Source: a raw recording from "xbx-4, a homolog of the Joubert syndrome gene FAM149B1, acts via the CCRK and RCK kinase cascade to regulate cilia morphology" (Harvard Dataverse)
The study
XBX-4 is the worm homolog of the Joubert syndrome protein FAM149B1. The authors filmed GFP-tagged XBX-4 in sensory cilia of live wild-type and dyf-18 mutant worms (DYF-18 is the CCRK kinase), in amphid, phasmid and AWA cilia, to make kymographs and measure velocities of any moving particles.

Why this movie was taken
It is one of several dyf-18 mutant recordings of amphid cilia, in the head. The deposit includes recordings used for kymographs and ones filed as not moving or discarded; which this is, is not stated. Grey is GFP::XBX-4 expressed from the xbx-4 promoter (promoter and tag order inferred from the file name); dendrites and tissue autofluorescence may also appear. One channel (488 nm), one focal plane, full field 512 x 512 px, 0.133 µm per pixel; 411 frames about 0.301 s apart, 0 to 123.3 s. No stimulus recorded; age, immobilisation and orientation unknown. Lightly smoothed, fixed contrast with gamma 0.5 (brightest spots may clip), no bleach correction. Probably motion-aligned by the authors, so shifting black edges and whole-image jumps or rotations can be artefacts.

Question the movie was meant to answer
In a dyf-18 mutant, where is GFP::XBX-4 in the amphid cilia, and does any of it move along them?

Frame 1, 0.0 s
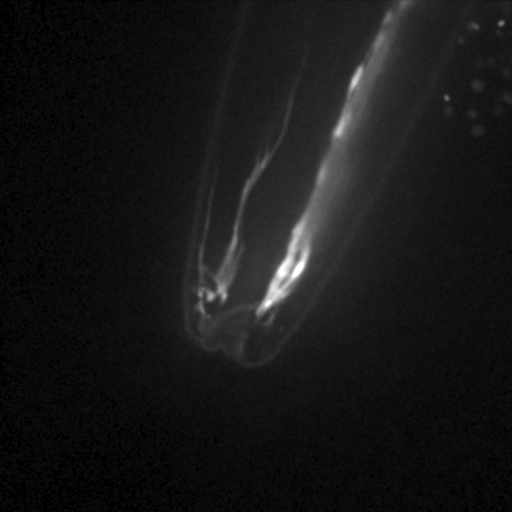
The worm's head ends in sensory organs, and the brightest here is an amphid: a bundle of dendrites running to the nose, each ending in one or more cilia, with the channel cilia gathered into a glia-formed channel that opens at a pore. In other worm work, kinesin-II and OSM-3 carry intraflagellar transport (IFT) trains from the ciliary base outward and dynein returns them, at roughly 0.5 to 1.3 µm/s; the kinase DYF-18 helps regulate this transport and cilium length and structure. The experiment asks where XBX-4 resides without DYF-18, and whether it rides such trains or stays put.

GFP::XBX-4 fills the amphid dendrites, with brighter stretches along them, so the protein is not confined to cilia. It is strongest near the nose, where two elongated concentrations probably mark dendrite endings and ciliary bases. Beyond these, labelled strands converge over several micrometres toward the presumed pore, so XBX-4 probably enters the mutant cilia, although the base-to-cilium boundary is unmarked. Thinner dendrites on the other side end in small bright spots, perhaps labial neuron endings. Haze beside the main bundle is probably out-of-focus dendrites. One frame cannot distinguish moving particles from stationary deposits.

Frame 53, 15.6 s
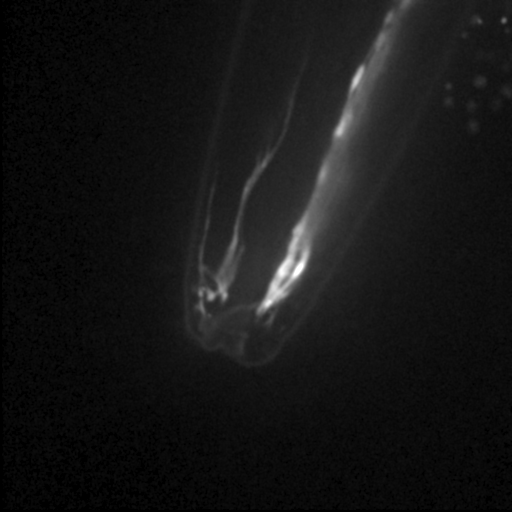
The amphid keeps its XBX-4 pattern in place over these 15.6 s. The two concentrations near the presumed ciliary bases, the strands converging ahead of them and the brighter dendritic stretches all hold their positions, as do the spots at the other dendrite endings. An IFT train at the speeds known from other worm work would cover roughly 8 to 20 µm in this time, more than the approximately 7 µm from the concentrations to the strands' end. These large pools are therefore not travelling as units. They probably reflect retained protein, or thicker parts of the neurons filled with it, although molecules could exchange within a steady pool.

Followed frame by frame, neither strand shows XBX-4 advancing along it. Repeated trains only about 5% brighter than the strand should have stood out, so frequent bright transport is absent here, while rarer or fainter cargo remains possible. The strands and some endings lose roughly a tenth to a sixth of their signal without a matching gain elsewhere, which suggests bleaching. The shifting spots beside the head lie outside the body outline and are not ciliary cargo.

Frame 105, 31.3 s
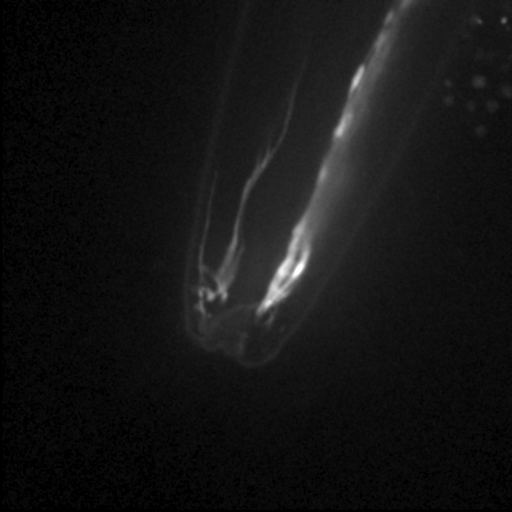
The amphid neurons keep XBX-4 in the same places for a further 15.6 s, so its distribution looks like a steady state even as the label fades. By 31 s the strands have lost about a quarter of their starting signal and the dendrites about a tenth. No compartment gains what another loses, so bleaching explains the fading better than movement of XBX-4. The two concentrations neither drain toward the nose nor grow. If XBX-4 enters and leaves these mutant cilia, the two flows must be nearly balanced; otherwise much of it is simply retained.

The brighter dendritic stretches also stay fixed for 31 s. In other neurons, motor-driven vesicles typically travel micrometres in seconds, so these stretches are probably local swellings, overlapping dendrites or anchored protein rather than cargo heading for the cilia. The spots at the thinner dendrite endings also keep their places.

No particle advances along the strands or the main dendrite from one frame to the next. Rare or very faint trains could still be hidden by the steady signal.

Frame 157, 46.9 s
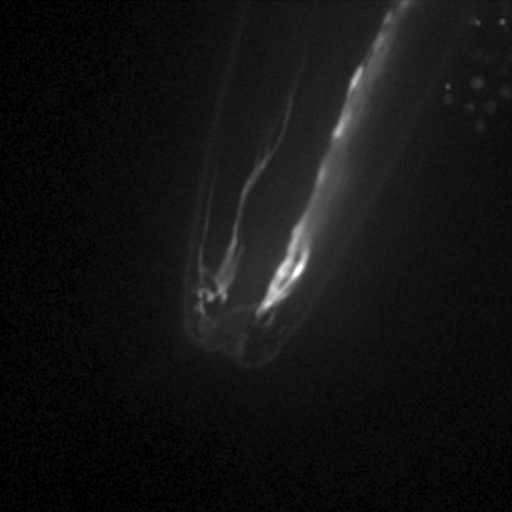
The amphid neurons still hold XBX-4 in the same pattern after 47 s, with both concentrations near the presumed ciliary bases, the strands ahead of them and the brighter dendritic stretches all in place. This persistence adds a constraint. A freely diffusing cytosolic protein would typically spread over many micrometres in this time, so a local excess only a few micrometres long should have evened out. The concentrations are therefore probably maintained by binding, by a barrier to exchange at the ciliary base, by continual resupply, or simply by a larger neuronal volume there; this label alone cannot separate these.

Every compartment is now clearly dimmer: the dendrites have lost about a fifth of their starting signal, the strands and other endings about a third. A loss shared everywhere fits bleaching better than XBX-4 leaving any one compartment. Its greater depth at the tips could mean that small, poorly exchanging compartments are not refilled from the dendrite, but slight focus drift could do the same. The small lateral shift carries the whole head, so it is not transport. No particle advances along the strands, though weak or rare trains remain possible.

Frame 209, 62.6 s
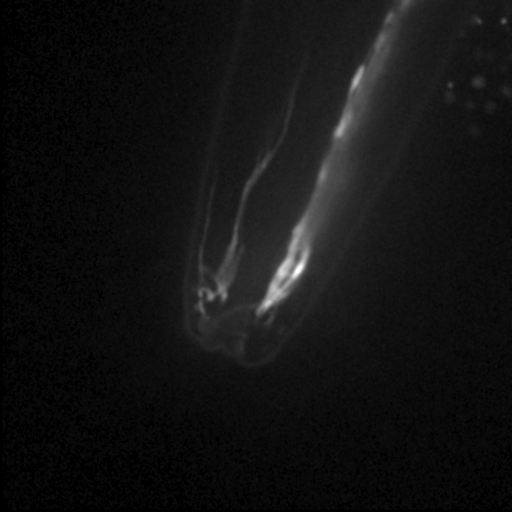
The amphid neurons again keep XBX-4 where it was. Past the movie's midpoint, both concentrations near the presumed ciliary bases, the gap between them, the tapering strands and the brighter dendritic stretches all keep their positions and shape. The thinner dendrites also keep their bends and terminal spots, so the small shift shared by the whole head is not cargo movement.

At known IFT speeds, a train would cross the roughly 7 µm from the concentrations to the strands' end in about 5 to 14 s, leaving a sloping track when the strand is followed through successive frames. Neither strand shows one, although repeated trains about 5% brighter than the strand would have. Closely spaced traffic that blurs into a uniform strand, or a small moving fraction, could still escape. The evidence thus favours a largely stationary visible pool in this mutant.

The label keeps fading everywhere, the strands to about 60% of their starting signal and the dendrites to about three quarters, as bleaching would produce. Fading of this kind does not measure turnover: individual molecules could still exchange, which photobleaching recovery would test.

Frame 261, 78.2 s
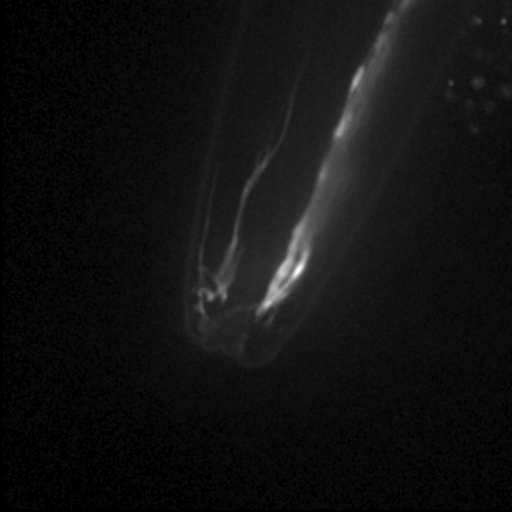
The amphid neurons keep XBX-4 in the same arrangement through 78 s: both concentrations near the presumed ciliary bases, the dark gap between them and the narrowing strands persist, and no discrete particle can be followed along them. The dendritic bright stretches and the thinner dendrites' terminal spots also hold their places.

The fading now reaches every compartment strongly. The strands have lost over 40% of their starting signal, the other endings about half, and the dendrites and the haze beside them about a third. The ciliary region gains nothing, so bleaching explains this better than XBX-4 moving from dendrites into cilia.

The stillness differs from what the same reporter can do in wild-type worms. In one wild-type amphid recording, GFP::XBX-4 moves outward along a strand near the nose in repeated trains at about 0.4 to 0.5 µm/s, whereas another wild-type recording shows no clear trains. XBX-4 can therefore ride at least some outward traffic, and losing DYF-18 may reduce its loading or the traffic itself. Single animals at different focus cannot prove this; more matched recordings, and a labelled IFT protein in the same mutant cilia, would test it.

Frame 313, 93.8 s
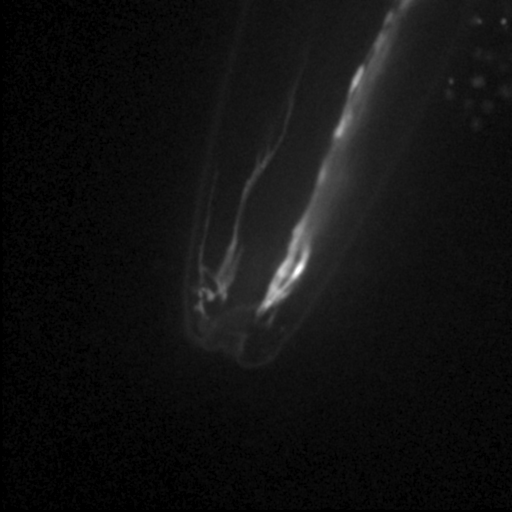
The amphid neurons still hold XBX-4 in the same arrangement at 94 s, with no distinct particle leaving the two concentrations or advancing along the strands. A small focus or tilt change near 92 s interrupts the smooth fading: compared with 78 s, the dendrites and the brighter concentration look up to about a tenth brighter, while the strands' end and one of the other endings dim by a fifth or more. Because separate structures change abruptly and together, the shift is not XBX-4 moving back down the cilia.

The shape of this stable pool says something about where XBX-4 sits. The brighter concentration is roughly 3 µm long and lies along the bundle, whereas the transition zone at the base of a worm cilium is only about 1 µm long (PMC3555792). XBX-4 is therefore probably not confined to a compact basal structure. It may fill the swollen dendrite ending, extend into the ciliary middle segment (about 4 µm long in wild-type channel cilia), or both. My earlier placement of these pools at the ciliary bases should stay tentative: they could partly be the cilia themselves, overlapping in one bundle. A transition-zone marker in the same mutant would decide.

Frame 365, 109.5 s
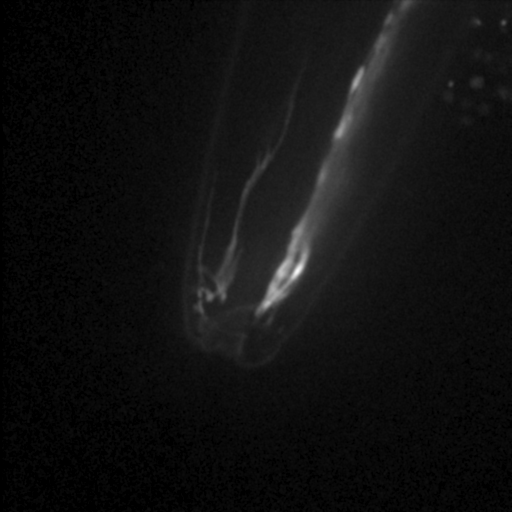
The amphid neurons keep the same XBX-4 arrangement through 109 s. Both concentrations, the gap between them and the tapering strands stay in place, and no particle can be followed along them. The brighter concentration and the dendrites behind it dim by about a sixth, more than the strands, as the focus change near 92 s partly reverses around 107 s on top of continued bleaching. With no gain ahead or behind, this is not export.

The labelled strands need not show the whole cilia. The pore is not marked, and the strong signal stops about 7 µm short of the visible front edge of the nose, with only faint marks beyond. The cilia may tilt out of focus there or have distal segments poor in XBX-4. The strong signal also stops several micrometres short of the nose edge in a wild-type recording. Short mutant cilia are a weaker explanation, because loss of DYF-18 lengthens sensory cilia in other worm work (PMC9391949). Only an axonemal marker could tell. The missing movement therefore applies only to the labelled, in-focus stretch, not necessarily to the whole cilium.

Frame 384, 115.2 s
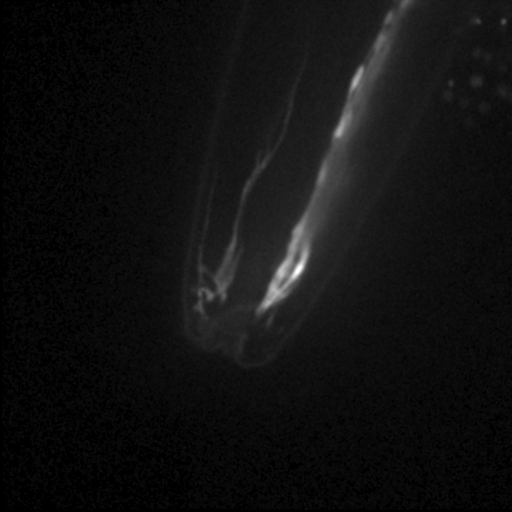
The amphid neurons keep XBX-4 where it was over these 5.7 s, and fine sampling makes the test stricter. Between views about 0.9 s apart, a train at known IFT speeds would move only about 0.5 to 1.2 µm, so a bright one could be followed stepwise. None is seen leaving either concentration or travelling along the strands or dendrites. Distal segments that are unlabelled or out of plane remain the likelier reason for the signal stopping behind the nose tip, since lost DYF-18 or DYF-5 activity lengthens cilia (PMC9391949).

In the last frame the view of the head begins to change: within 0.3 s the brighter concentration and the nearer bright dendritic stretch gain about 15 to 20%, while the strands' end and another dendrite ending dim by a similar amount. Structures more than 10 µm apart change together, far too fast for transport between them, so the tissue is tilting or moving through focus. The visible XBX-4 still behaves as a stationary pool, though faint trains or molecular exchange remain possible.

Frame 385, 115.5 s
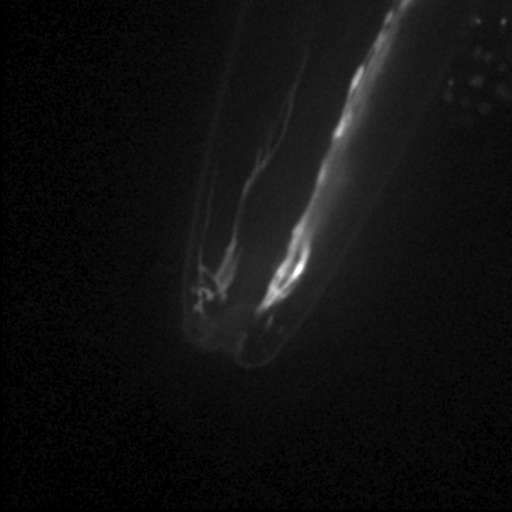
The worm's head tilts or moves through focus during this single 0.3 s step, so the amphid and the other endings change appearance at once. The nearer bright dendritic stretch gains about 30%, and the brighter concentration about 10%, as both come into focus. At the same time the strands' end and the bright spot at another dendrite's ending lose about a sixth, that ending changes outline, and the fork on a thin dendrite becomes more distinct. The two concentrations, the dark slit between them and the strands keep their places in the bundle.

Transport cannot explain this. At known IFT speeds, a train would advance only about 0.15 to 0.4 µm in this time, close to the optical resolution limit, whereas these changes span tens of micrometres and occur in opposite senses in separate neurons. A small body movement or focus slip is likely; nothing here tells which. The brightening is also not new XBX-4: it shows how strongly apparent amount in a single plane depends on depth. The case for a stationary visible pool rests on the longer record, where the same plane was held.

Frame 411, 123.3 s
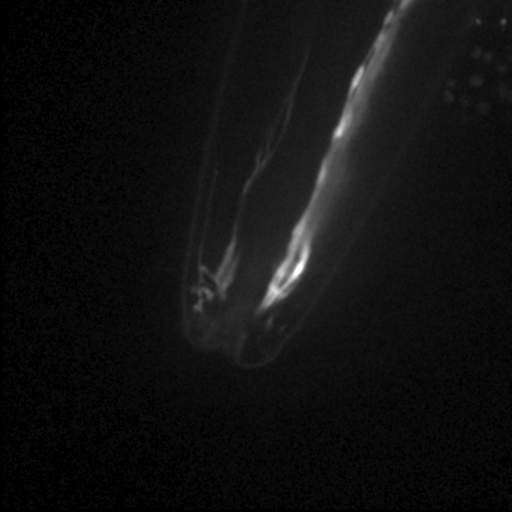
The amphid neurons settle into a slightly different optical section by about 115.8 s and then hold still to the end. Relative to a second before the step, the brighter concentration is about a third brighter and the nearer bright dendritic stretch almost twice as bright, while the strands' end and the other dendrites' endings are dimmer and differently outlined. One thin dendrite now looks split near its bend, probably because a neighbouring process has come into view. Because the new view lasts, it is a change of focus or head tilt rather than a flicker, and no neuron need have changed shape.

Within this plane XBX-4 stays put: along the dendrites, most concentrated in the two pools near the nose, and in the strands ahead of them. A train would cover about 4 to 10 µm in these 7.8 s, yet no particle can be followed out of the pools or along the strands. Faint specks on one thin dendrite stay visible without advancing. The faint marks ahead of the strands are now two short streaks. They could be distal ciliary segments or other sensory endings and show no sign of accumulating delivered XBX-4.

In this dyf-18 mutant, the visible XBX-4 is therefore mainly a non-travelling pool, probably held by binding, restricted exchange or local neuronal volume. Rare or weak trains and molecular turnover remain untested. The outward trains in one wild-type recording make a DYF-18 effect plausible, not proven.

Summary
Amphid neurons extend dendrites to the nose, where cilia normally form around a glial channel. In other worm work, IFT motors supply these cilia, and the DYF-18 and DYF-5 kinases restrict their length (PMC9391949). In this mutant, GFP::XBX-4 labels the dendrites throughout the movie, with two elongated concentrations near the nose and strands converging ahead of them, probably dendrite endings and proximal cilia. From 0 to 78 s all these structures keep their places while the label fades everywhere, by about a third in the dendrites and over 40% in the strands, probably by bleaching. Small focus changes occur near 92 and 107 s. Between 115 and 115.8 s the head tilts or moves through focus: the dendrites and brighter concentration sharpen and brighten, while the strands' end and other endings dim and change outline; a thin dendrite then looks split. This view lasts to 123.3 s. Followed frame by frame, no XBX-4 travels along the strands. It therefore behaves as a non-travelling pool, perhaps held by binding, restricted exchange or local neuronal volume. Individual molecules could still exchange within it.

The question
The movie answers largely for the labelled, in-focus stretch. GFP::XBX-4 lies along the amphid dendrites, most strongly in the two concentrations and converging strands near the nose (0, 46.9, 78.2, 115.2 and 123.3 s). It probably enters the cilia, but no marker fixes their bases or tips. No particle moves along the strands; repeated trains about 5% brighter than the strand should have been detectable in each interval. Rarer, fainter or out-of-plane trains could be missed. In one wild-type amphid recording the same reporter moves outward in repeated trains at about 0.4 to 0.5 µm/s, while another wild-type recording shows no clear trains. The contrast fits a role for DYF-18 in moving XBX-4, but with few animals and different focus the stillness cannot be firmly attributed to its loss.

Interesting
1. Two bright dendritic stretches, roughly 20 and 27 µm behind the two concentrations, stay fixed for 123 s. They could be swellings, overlapping dendrites or anchored XBX-4. The nearer one almost doubles in brightness at the 115 s focus change, so apparent amount depends strongly on depth. I am confident they persist, but unsure why. A co-expressed soluble red protein would reveal local volume; photobleaching recovery would test anchoring.

2. The two concentrations flank a dark slit about 5 µm long. It could be space occupied by glia or unlabelled neurons, or a gap between separated cilia; misaligned cilia are possible in this mutant. The slit is clear, its identity a guess. Glial, membrane and transition-zone markers, with wild-type comparison, would test this.

3. Faint streaks lie ahead of the strands, looking looped at 0 s and like two short streaks by 115.2 to 123.3 s. They could be XBX-4-poor distal segments or other endings; the apparent change is probably focus or tilt. My confidence is low. Fast z-stacks with an axonemal marker would separate these.

